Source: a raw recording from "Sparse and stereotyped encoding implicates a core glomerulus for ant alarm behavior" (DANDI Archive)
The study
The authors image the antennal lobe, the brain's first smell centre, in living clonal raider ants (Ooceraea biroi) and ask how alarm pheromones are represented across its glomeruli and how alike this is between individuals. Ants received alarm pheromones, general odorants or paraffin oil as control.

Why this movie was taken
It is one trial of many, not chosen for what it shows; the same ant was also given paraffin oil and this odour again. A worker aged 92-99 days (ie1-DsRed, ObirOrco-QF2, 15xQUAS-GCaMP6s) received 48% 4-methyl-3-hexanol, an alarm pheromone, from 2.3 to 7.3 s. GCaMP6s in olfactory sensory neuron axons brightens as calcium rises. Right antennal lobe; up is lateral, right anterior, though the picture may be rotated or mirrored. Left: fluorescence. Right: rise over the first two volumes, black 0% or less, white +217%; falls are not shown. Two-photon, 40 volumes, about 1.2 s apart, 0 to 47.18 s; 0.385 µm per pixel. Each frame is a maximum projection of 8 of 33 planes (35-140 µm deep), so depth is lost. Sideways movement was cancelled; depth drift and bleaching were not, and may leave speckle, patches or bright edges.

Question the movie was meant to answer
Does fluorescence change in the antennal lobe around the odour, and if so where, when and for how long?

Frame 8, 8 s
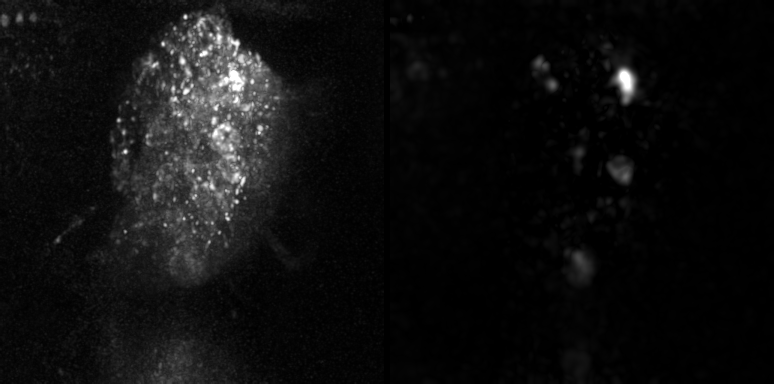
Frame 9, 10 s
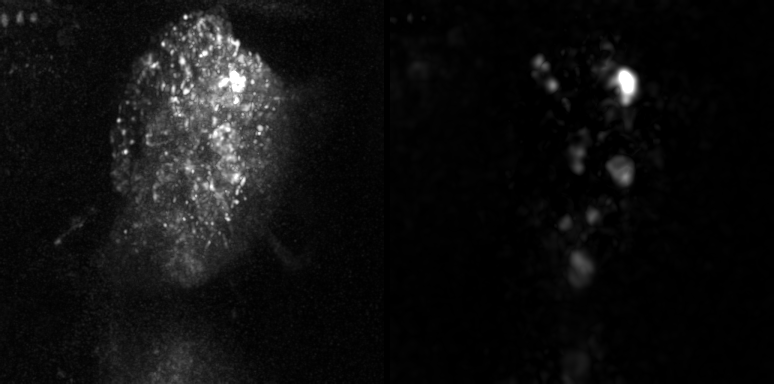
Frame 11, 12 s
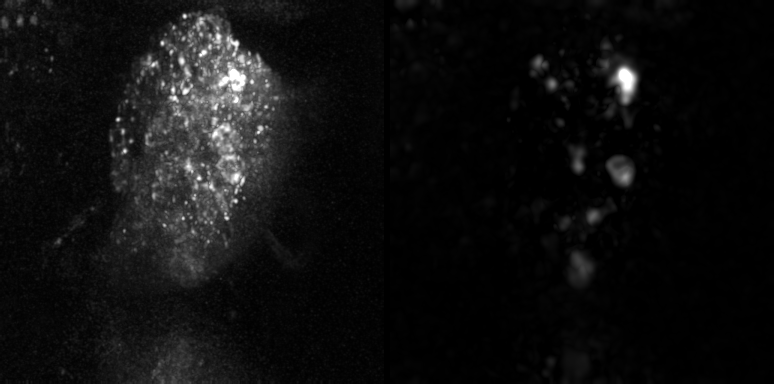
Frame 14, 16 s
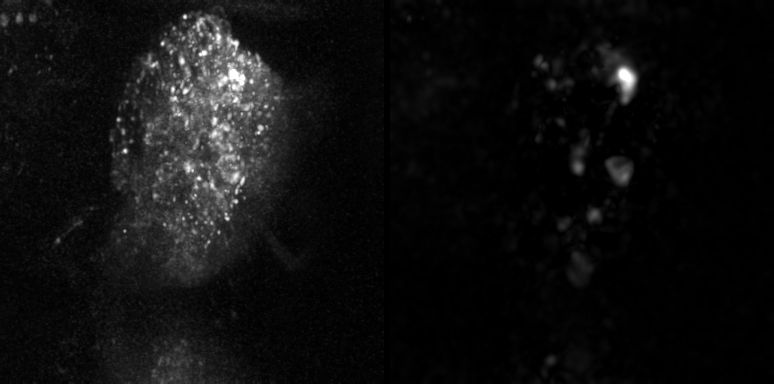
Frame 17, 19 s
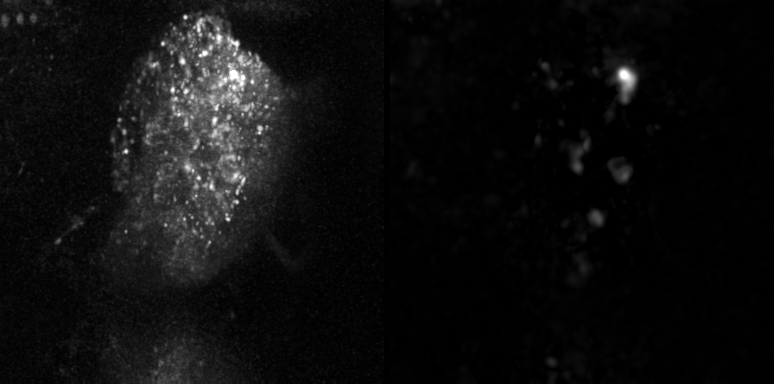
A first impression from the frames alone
One glomerulus-sized unit recovers with a longer half-time, not only from a larger peak. Seen: the strongest unit stays at or above the display limit until about 24 s, then falls from about +140% (30 s) to +97% (36 s) and just under +60% (42 s), a half-time near 10 s. The blunt-end unit lost about 40% of its rise between 12 and 16 s, a half-time near 5 s. A fractional fall does not depend on peak size, so the long tail is unlikely to be only a large signal taking longer to reach the noise. Known: GCaMP6s usually loses much of its signal within a few seconds after a brief event. Inference: this receptor channel may adapt little, keep firing after the odour, or respond to residual vapour that no longer activates the others. Such a channel could prolong the alarm state. The two rates come from different times, and depth drift is uncorrected, so the comparison is approximate. Persistence was also seen in the repeat, but was shorter.

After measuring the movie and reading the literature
One ant smell unit fades slowly, not uniquely
After a five-second puff of an ant alarm scent, the strongest spot in the ant's smell centre faded more slowly than its neighbours in this trial, but in the same ant's repeat the lead disappeared once falling baseline was allowed for, and lingering scent was never measured.

The test most damaging to the finding comes first. In the same ant's repeat, using only pixels that never clip, the strong unit is second of 7 in slowness raw, third after a linear baseline, and indistinguishable from the blunt unit (9.3 against 9.7 s) if the baseline fell early. As the slowest unit it therefore holds in 1 of 2 trials.

In the main trial the first reader's numbers stand. The core is clipped at +217% until about 24 s and then falls through +120% at 30 s, +84% at 36 s and +51% at 42 s; the blunt unit halves in 3.4-3.7 s. The upper part of the patch is slowest of 8 units by dF/F under three baseline assumptions (10.6-13.2 s), but second in the left panel. Two faults exaggerate the contrast: clipping inflates the core (19.5 s), and hidden falls of 23-31% shorten the blunt and wedge units. After correction the blunt unit takes 6.9-8.9 s. The patch is not uniform: its lower half is faster. Paraffin gives no sustained rise there.

What survives is broader and comes chiefly from another ant. In rec_16003848, never-clipped pixels of similar rise give 4.2 s in one blunt-end unit and 15-17 s in two strong units, whatever the baseline, and the left panel agrees. That is one ant, three of eight units; pixels near a bright core carry its blurred light, and identity across ants is unproven. A third ant has slow mirrored spots, 14.1 and 11.7 s, but another is slower (17.8 s), untested for drift.

The cause is untested. Fractional decay is independent of size only in a linear chain. Lingering vapour acting on receptors of different sensitivity could give such a spread, as a toy model shows is possible, and the rise arrives about 5 s after nominal onset, so the pulse at the antenna is unknown. Indicator saturation is also open: peak and decay correlate in one of four movies. Weak adaptation or continued firing is not excluded. No behaviour was recorded, so prolonged alarm is speculation. The projection itself, the largest dF/F over 8 of 33 planes, with drift, can create part of the effect.

The source paper could not be opened. Its companion plots alarm-glomerulus time series and reports a slower decline with age. Receptor- or glomerulus-specific prolonged responses are established in flies. At most this is an ant instance of a known kind, needing unprojected planes and a measured odour pulse.

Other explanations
1. Residual vapour plus saturating dose-response (about 45%). For: rise reaches half near 7.5-8 s although odour is listed for 2.3-7.3 s, so the real pulse is unknown; decay accelerates, as leaving saturation would; a toy model with one 8 s vapour decay gives t50 9-32 s as sensitivity varies (it shows possibility only). Against: units with similar displayed rise differ over threefold in one ant, which needs sensitivity to be unrelated to rise. Untested: no vapour trace.
2. Receptor- or neuron-specific offset (about 25%). For: blunt unit fast raw in both trials (3.4 and 4.1 s) and a blunt-end unit fast in rec_16003848 (4.2 s). Against: the strong unit leads in only 1 of 2 trials; corrected blunt values range 6.3-9.7 s. Untested: no spikes.
3. GCaMP6s or calcium saturation (about 15%). The premise that fractional fall is independent of size holds only for a linear chain. Peak versus t50 rank correlation is mixed: 0.50, 0.16, 0.71 (p 0.01), 0.32 in four movies, so size may explain part.
4. Depth drift and baseline fall (about 15% as main cause). For: falls of 23-43% at fast sites in the two trials; repeat loses separation after correction. Against: odour-locked, absent in paraffin; rec_16003848 contrast survives correction.
5. Clipping: certain contributor; cannot explain never-clipped pixels.

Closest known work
PMC11265976 (opened in part): nearest in system, same species, line, sensor and method; PG_b's response to 3-hexanone declined more slowly in old than young ants. Differs: another odour, compares ages rather than glomeruli. 
PMC4735300 (opened, find): nearest in idea; Drosophila Or42b fires tonically for minutes after a 0.5 s pulse of some ligands, and two other neurons driven by one of these ligands do not. Differs: spikes, receptor transfer, much longer. 
PMC5960692 (opened, find): Drosophila receptor axons in glomeruli show odour- and glomerulus-specific on, off and prolonged calcium responses with a measured pulse. 
PMC3499765 (opened, find): dynamics and adaptation depend on receptor and concentration. 
PMC4994068 and PMC2841603: openings in search results only, not opened.
Left as new: only that units of an ant lobe given 4-methyl-3-hexanol show unequal decay, if the unread source does not already plot it.

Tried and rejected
Processing check: yes, the excerpt can produce part of this. Each right-panel pixel is the largest dF/F among 8 of 33 planes, so the plane shown can change over time and units at different depths merge; falls are hidden; the top is clipped; drift is uncorrected; the baseline is two volumes. The left panel is a different maximum, brightened and clipped, so its baseline is only an approximate correction. Unprojected planes were not available.
Fixed-window log-linear fits: unfair, fast units hit the zero floor. Exponential-plus-offset fits on the left panel: wedge 13.2 and left 12.9 s exceed several units, i.e. against a unique slow unit; core unusable (97% of pixels clipped). Matched-amplitude decay 60 to 30% on right panel: undefined for the core. Bootstrap intervals use correlated pixels and are descriptive. The earlier statement of a +209% blunt-end unit was weakened because up to 24% of those pixels clip; replaced by the never-clipped test of a check. A check failed and was rerun as a check.

